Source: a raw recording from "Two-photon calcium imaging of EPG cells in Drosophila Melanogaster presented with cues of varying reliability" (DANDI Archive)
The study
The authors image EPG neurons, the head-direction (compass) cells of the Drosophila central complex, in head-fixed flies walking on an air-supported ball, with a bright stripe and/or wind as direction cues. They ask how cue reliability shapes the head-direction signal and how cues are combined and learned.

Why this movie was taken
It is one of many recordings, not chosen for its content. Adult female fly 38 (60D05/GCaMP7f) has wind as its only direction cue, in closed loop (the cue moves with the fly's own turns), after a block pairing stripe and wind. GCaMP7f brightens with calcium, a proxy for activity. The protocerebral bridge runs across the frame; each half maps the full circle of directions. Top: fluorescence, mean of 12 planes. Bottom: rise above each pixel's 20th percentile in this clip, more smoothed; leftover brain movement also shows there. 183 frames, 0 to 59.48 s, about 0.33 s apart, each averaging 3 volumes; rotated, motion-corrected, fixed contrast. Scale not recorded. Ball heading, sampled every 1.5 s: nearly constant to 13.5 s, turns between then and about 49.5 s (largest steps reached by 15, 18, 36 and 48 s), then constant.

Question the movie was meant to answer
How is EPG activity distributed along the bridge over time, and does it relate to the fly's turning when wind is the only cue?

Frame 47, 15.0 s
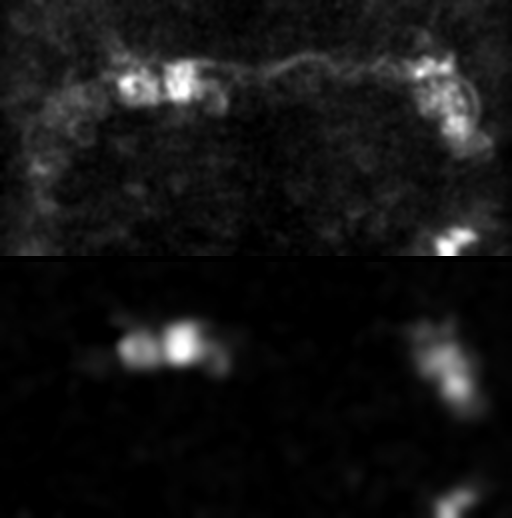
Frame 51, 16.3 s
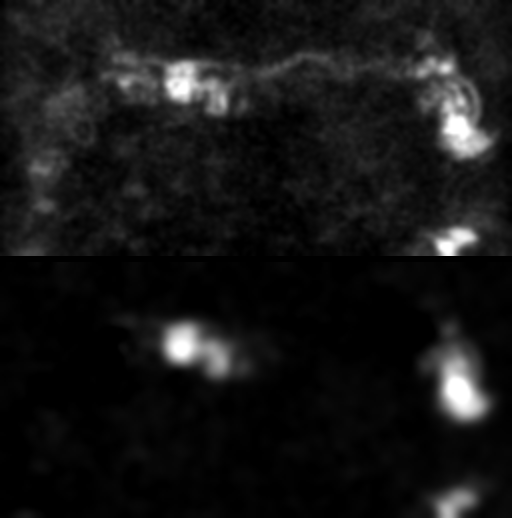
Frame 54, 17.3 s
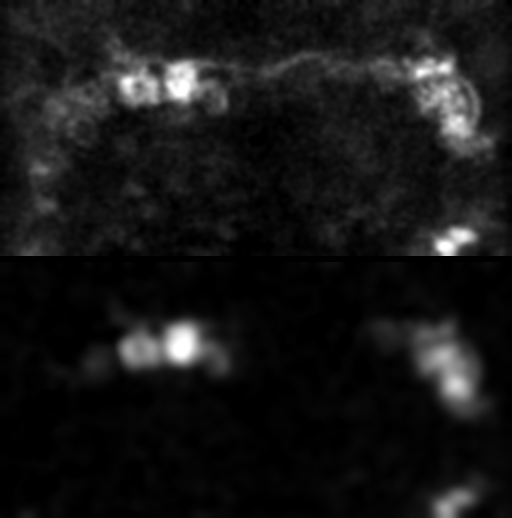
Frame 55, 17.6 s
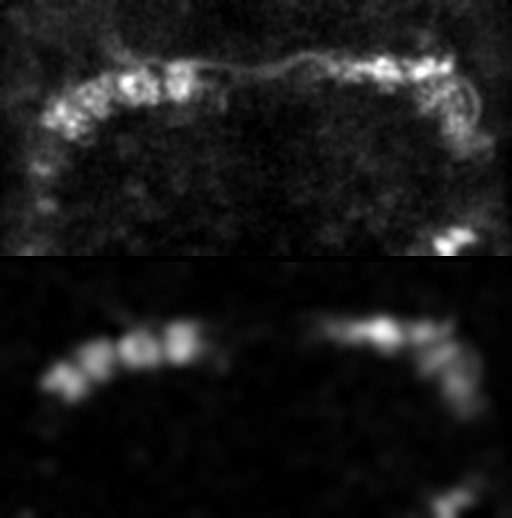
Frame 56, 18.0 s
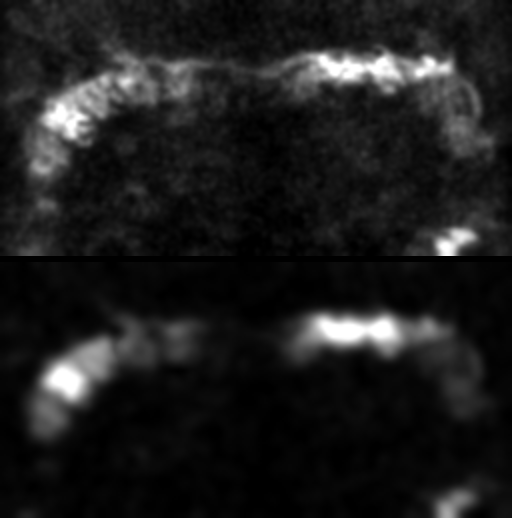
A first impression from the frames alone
The compass loses its alignment with the ball mainly by undoing its first turn, not by uniformly under-rotating. The bump edges forward by 15.0 s (about 30° for a 58° ball turn), then both copies return to about their starting glomeruli by 16.3 s, while ball samples read 51° and then 44°. About 45-50° of the roughly 75° slip is therefore already present before the fast rotation, which itself nearly keeps pace (about 140° for 163°). The new alignment then lasts about 40 s. A uniformly low integration gain would spread the loss over every turn. A discrete backward reset looks more like an anchor (wind, or a map learned during pairing) rejecting the self-motion update while the bump is weak, or a failure of turn input at movement onset. Which of these is a guess, and the 1.5 s ball sampling could hide a fast out-and-back turn.

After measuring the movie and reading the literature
Fly compass slips as walking resumes after stop
In one event in one fly guided only by wind, the compass signal edged forward and slid back to its resting place as the fly began turning after a long stop, although the ball had turned about 50 degrees; this slide accounts for only a small part of the lost alignment, and its cause cannot be told from this recording.

What could not be tested comes first. Whether the ball really stayed turned between its 1.5 s samples, and where the wind pointed, decide the cause, and neither trace is available here. The claim that alignment is lost mainly by undoing the first turn came out negative.

EPG neurons hold a bump of activity whose position stores heading; each half of the bridge carries a copy. After some 13 s of standing, the ball reads -7, 51, 44 and 207 deg at 13.5, 15, 16.5 and 18 s.

The movement is real, as one event. Both copies advance 36-43 deg by 15.0 s, slide back 41 deg by 16.3 s, then sweep across. Resting noise over that span is 3-5 deg. The 16.3 s pattern is almost the 13.4 s pattern (cosine 0.994) and unlike 15.0 s (0.840), without brain motion. As ball samples beside these are -7 and 44, about 50 deg of alignment was lost before the fast turn, whatever angle scale is used.

The retreat, however, was the smallest of three shares of slip in 96 of 99 analysis settings, and the largest in none of the 15 that track the later ball best. With the halves averaged and a 0.1 s lag, the first turn loses 37 deg, the retreat 17 and the fast turn 44. The 15.0 s pattern also equals that of 0 and 3.6 s, when the ball read about 0, so the bump moved within its resting range. It was bright by 13.4 s, not weak, and the return was gradual. The first reader was right that gain is not uniform: 0.29 in the first turn, 0.75 in the fast one.

A hidden counter-turn of the ball could explain the retreat. No constant lag, gain, offset and calcium smoothing reproduced the sampled steps (0 of 99), so the slip stands, but its cause is untested. An anchor is strained (inference): in closed loop the wind should have turned with the ball.

None of five other movies shows the same event; only three had a readable onset. Offset shifts above 30 deg in both halves occur in four of the five, with a flat ball in three (6 of 85 intervals), against none in fly 43 after pairing or in this movie. That weakens, without excluding, ordinary drift as the reading.

The nearest paper I opened, PMC5440168, already reports shifts between bump and heading in darkness; slow turns are known to be poorly integrated. My judgement is ordinary slip plus drift (50%), then a hidden ball turn (32%). Averaging planes and volumes could not create the return; sparse, smoothed ball data could create the mismatch.

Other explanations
1) Fast out-and-back ball turn between the 1.5 s samples, about 32%, explaining the retreat though not all the slip. FOR: both copies move smoothly as in a real counter-turn and re-advance to the 15.0 s place by 17.3 s; the sample of 44 could lie on the rising flank of the fast turn; archived heading is LOWESS-smoothed. AGAINST: 0 of 99 settings of constant lag, gain, offset and first-order calcium smoothing reproduced the +58 and -7 sampled steps (largest first step 37). Variable lag or other smoothing was not tested. The decisive test, full-rate ball heading, could not be run.
2) Anchor (wind or learned map) pulling the bump back, about 10%. FOR: return is to the resting pattern (cosine 0.994). AGAINST: a wind tube following the ball should no longer point to the old place; the fast turn adds slip and nothing corrects it for 40 s; bump not weak. Wind position unavailable, so untested.
3) Uniformly low gain, about 3%. The unevenness is scale-free: bump/ball 0.29 in the first turn, 0.75 in the fast turn, 0.36-1.19 later (mean of halves), and no uniform gain makes a return. Caveat: values near 0.9 for later large turns follow partly from calibrating on that period.
4) Motion, focus or bridge-edge compression, about 5%. Edge compression can distort angles, hence the shares, but not make one pattern occur at ball -7 and 44.

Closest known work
Nearest opened: PMC5440168 (opened at passages), EPG bump against heading in darkness, 'some drift' and 'larger, low frequency shifts', citing Seelig and Jayaraman 2015. Same: bump and ball heading come apart. Differs: darkness not wind; no onset return in passages read. 
PMC12321575 (opened, source): offset variability with wind; no event-level onset analysis found. 
PMC9286743 (opened at passages): model with impaired integration at small angular velocities, reporting that flies show this (Seelig and Jayaraman 2015); fits under-rotation, not the return. 
PMC4704792 (recalled as the 2015 paper; not in the open collection, unread). 
PMC10060160 (search hit only): head-direction drift and reorientation. 
What is left as new: one bump return at onset, of untested cause.

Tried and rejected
Could not be run: full-rate ball heading and wind position at 13-18 s; collecting many onsets split by bump strength and wind; moving the wind during a stop.
Rejected causes: brain motion, repeated frames, saturation; constant lag with first-order calcium smoothing, 0 of 99.
Methods changed: arc centre of mass replaced by glomerular PVA because halves differ in scale (slopes 0.74 and 1.13); scale-free pattern match added.
Corrected in this version: I had said offset shifts occur in all five clips. With amplitude gating and both halves agreeing it is 4 of 5. I had cited bump 143 for ball 109 as gain above 1; in ball-calibrated units it is about 0.9. Percentages for the rivals are judgements, not fits.
Not counted: phase in the faded bump of fly 38 before pairing; fly 44's 12-13.5 s step, ambiguous by a full turn, although the gated list includes it.
Projection and excerpting: mean of 12 planes and 3-volume (0.33 s) averaging cannot make a four-frame return in both halves, but blur fast motion. The 1.5 s ball sampling and smoothing of heading can make a mismatch appear.

